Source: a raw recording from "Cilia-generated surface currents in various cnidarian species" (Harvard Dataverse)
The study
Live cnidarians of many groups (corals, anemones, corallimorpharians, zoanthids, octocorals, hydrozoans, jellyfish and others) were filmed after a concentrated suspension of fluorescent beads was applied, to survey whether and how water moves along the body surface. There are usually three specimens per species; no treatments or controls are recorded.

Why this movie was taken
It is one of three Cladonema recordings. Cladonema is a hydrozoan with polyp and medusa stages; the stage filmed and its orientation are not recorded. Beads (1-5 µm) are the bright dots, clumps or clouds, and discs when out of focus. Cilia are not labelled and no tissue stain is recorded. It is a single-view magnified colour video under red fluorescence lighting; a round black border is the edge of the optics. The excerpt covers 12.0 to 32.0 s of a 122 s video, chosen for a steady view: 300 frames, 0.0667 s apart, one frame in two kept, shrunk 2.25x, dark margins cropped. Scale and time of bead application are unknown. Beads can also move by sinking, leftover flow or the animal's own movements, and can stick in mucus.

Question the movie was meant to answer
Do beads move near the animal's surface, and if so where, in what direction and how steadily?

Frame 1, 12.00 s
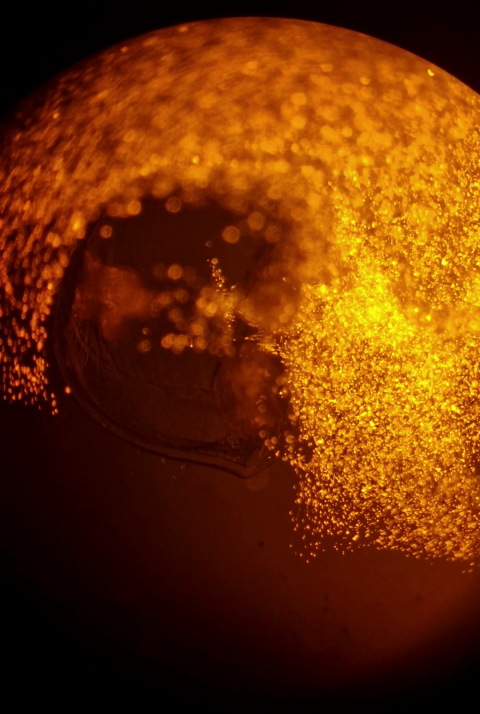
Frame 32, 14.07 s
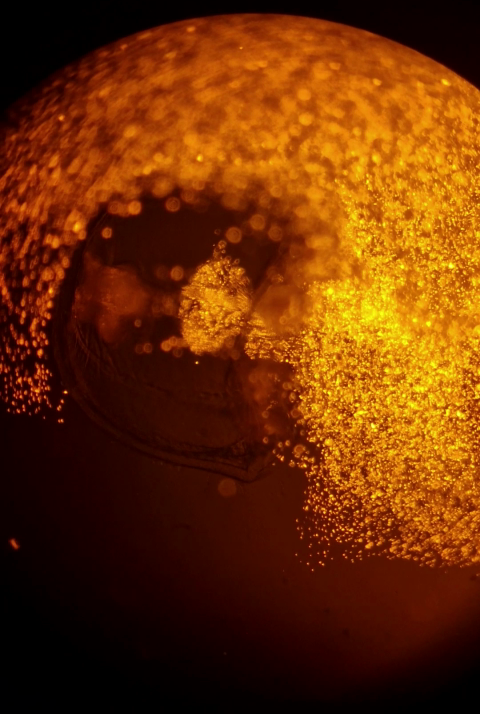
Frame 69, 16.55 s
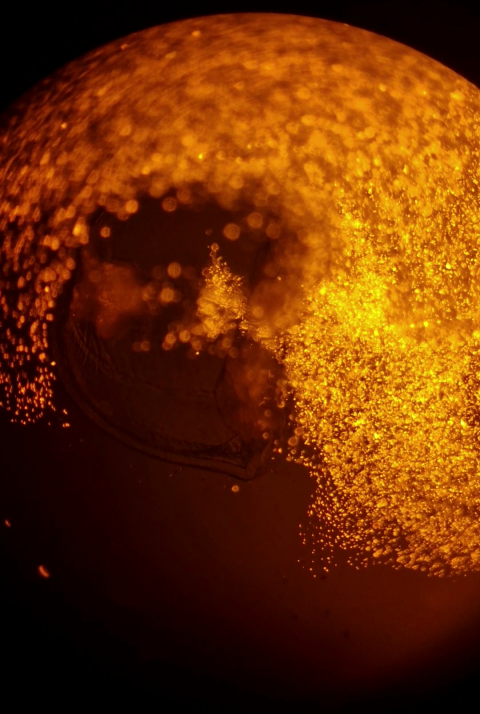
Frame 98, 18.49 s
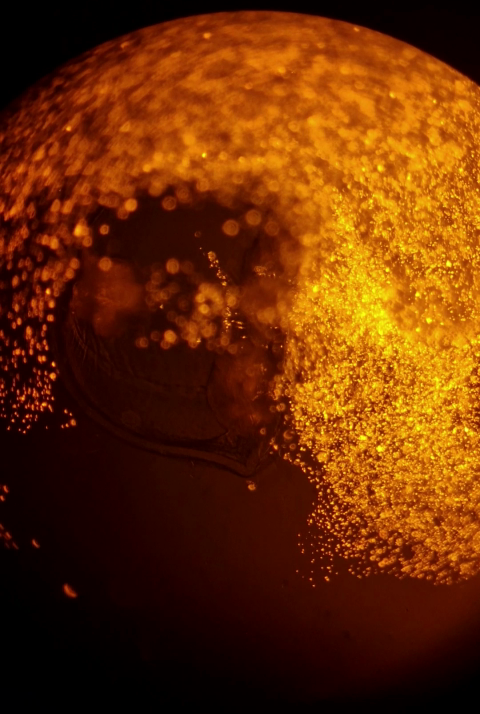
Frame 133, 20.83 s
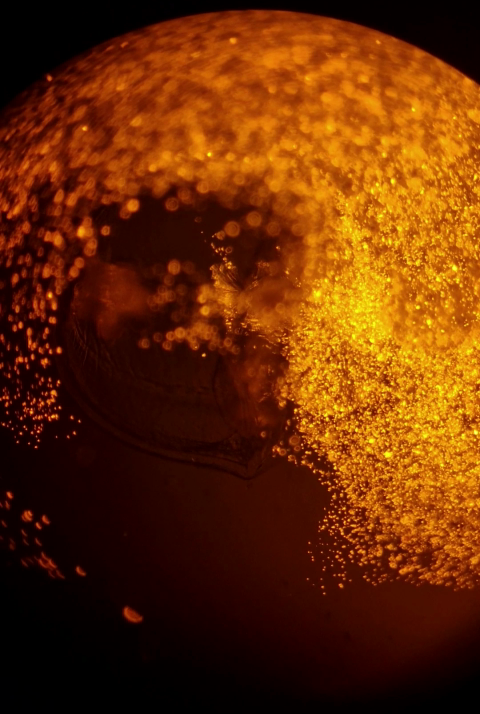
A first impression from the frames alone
Emptying in two weak contractions that deform the bell along different axes. Seen: at about 15.6 s the margin jerks toward the apex, and inward-moving beads reverse and leave. At about 17.2-17.6 s the side wall narrows and most of the remaining sharp beads go. Established: a hydromedusan swimming stroke normally recruits the subumbrellar and velar circular muscle together, while radial or longitudinal fibres can shorten the bell locally. Inference: the resting medusa may empty its cavity by recruiting separate muscle fields one after the other, a graded ventilatory act distinct from swimming. A local reaction to beads at the margin is also possible, as is one event seen through changing tilt.

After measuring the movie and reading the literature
Jellyfish bell pushes beads out in two twitches
In one of three Cladonema recordings, a jellyfish pushed beads out of its bell in two twitches 1.7 seconds apart, the first moving mostly the rim and the second moving the rim and one side wall, but rocking of the animal accounts for part of this and the muscles involved were not seen.

What fails or is missing comes first. The claim that a resting medusa recruits separate muscle fields in turn as a ventilatory act needs a muscle signal, a second view and a bead-free control; none exists. It also needs the pair to recur: one pair was seen in 1 of 3 movies, and 0 of 2 other specimens show it. A rigid-motion test, added at revision, cut into the description: shift plus about one degree of rotation explains 64% and 66% of the tissue displacement in the two events.

What remains is a real pair of events. In specimen 2, apparently a medusa on its side with the opening at right (inference), refilling is interrupted at 15.5-15.6 s: the margin/velar edge moves 11.5-15.5 px toward the apex and the lower wall 2-3 px. At 17.2 s the lower wall moves 4-7 px and the margin a further 4-7.5 px. The bright plume area in the bell drops at each event, from 7368 to 2885 px and then from about 3000 to 1296 px. After the best rigid motion is removed, event 1 is margin-only (6.0 against 0.0 px), whereas event 2 moves margin and wall together (3.3 and 2.3 px). So the balance differs between events, but event 2 is neither a pure wall contraction nor a symmetric narrowing; the opposite side does not move in.

Could the recording make this? The stage did not move and no frames repeat. The movie is a single projection, so out-of-plane tilt could imitate part of the change in balance, and plume area is not volume. Dropping every second frame limits onset timing to about one frame but cannot create the events. The excerpt covers 20 of 122 s, so rates cannot be given.

Slow refilling follows, with wall and margin returning in a near-fixed ratio (0.40-0.42), close to the two events' summed ratio of about 0.44. This suggests elastic recovery (inference). In specimen 3, 4 of 4 abrupt events are margin-led; specimen 1's two are unreadable. Bell events keep no common phase with the rhythmic manubrium-like body.

The nearest paper opened, PMC11681554, already describes radial muscle that folds hydromedusan bells globally or locally, apart from swimming. The passages read of the source paper do not describe this behaviour. What is new is one measured pair of events in one animal. The likeliest account is the same kind of contraction twice, with different regional involvement and some rocking; cause, muscles and purpose are untested.

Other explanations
(a) Same contraction type twice, with a different sector or amount recruited. For: margin and wall both move in event 2 after the rigid fit; 4 of 4 events in specimen 3 are margin-led; local radial bending is known. About 40%.
(b) Rocking or tilt creating most of the difference between events. For: rigid motion explains 64-66%; upper bulb and lower wall both move up in event 2. Against: residuals of 2.4-4 px, and the left apical wall moves about 1 px. Out-of-plane tilt cannot be tested. About 25%.
(c) Event 2 as a passive snap, or unsticking of a wall under tension. For: abrupt and strongest mid-wall. Against: margin, upper bulb and manubrium-like body move with it. About 10%.
(d) Weak swim strokes with partial recruitment: about 5%; muscle type is not visible.
(e) Stage or frame artefact: under 2%.
(f) A response to the beads overlaps with all of these; no bead-free control exists.

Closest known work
Nearest: PMC11681554 (opened by keyword), review of jellyfish nervous systems. Same: non-swimming bell deformation by radial smooth muscle, global (crumpling) or local (margin folding in food passing), separate from the circular swimming muscle. Different: other species, no paired events, no cavity emptying. What is left as new is only one measured pair of events in one Cladonema.
PMC7524552 (opened): radial smooth and circular striated muscle layers in Clytia; anatomy and regeneration, no such behaviour.
PMC12079735 (opened): Polyorchis swim model; velar radial muscle can direct the jet; cites King and Spencer 1981 on crumpling. Different: swimming.
PMC8180259 (opened, keywords gave no match; abstract): two swimming modes in Trachymedusae.
PMC13111671 (opened): source paper, above.
PMC6784291 (not opened; abstract): swim-stroke kinematics in Eutonina.

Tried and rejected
Stage shift and duplicate frames rejected. A whole-animal rigid motion alone is rejected as a full account but explains about two thirds of the displacement (synthetic rotation control fitted fully). Lock to the rhythmic manubrium-like body (period 1.63 s in specimen 2, 1.57 s in specimen 3): no common phase in 6 events (0.17, 0.25; 0.71, 0.05, 0.77, 0.78). Discarded tracks: late apex-wall and left-diagonal lines, which jumped onto beads, the x=235 wall line, and bead templates (178,273) and (200,367). The inward bead patch on the left wall of specimen 3 (events 54 and 70) is not used, since free beads cannot be excluded. Not runnable: muscle signal, side view, bead-free control, the remaining 102 s of video.

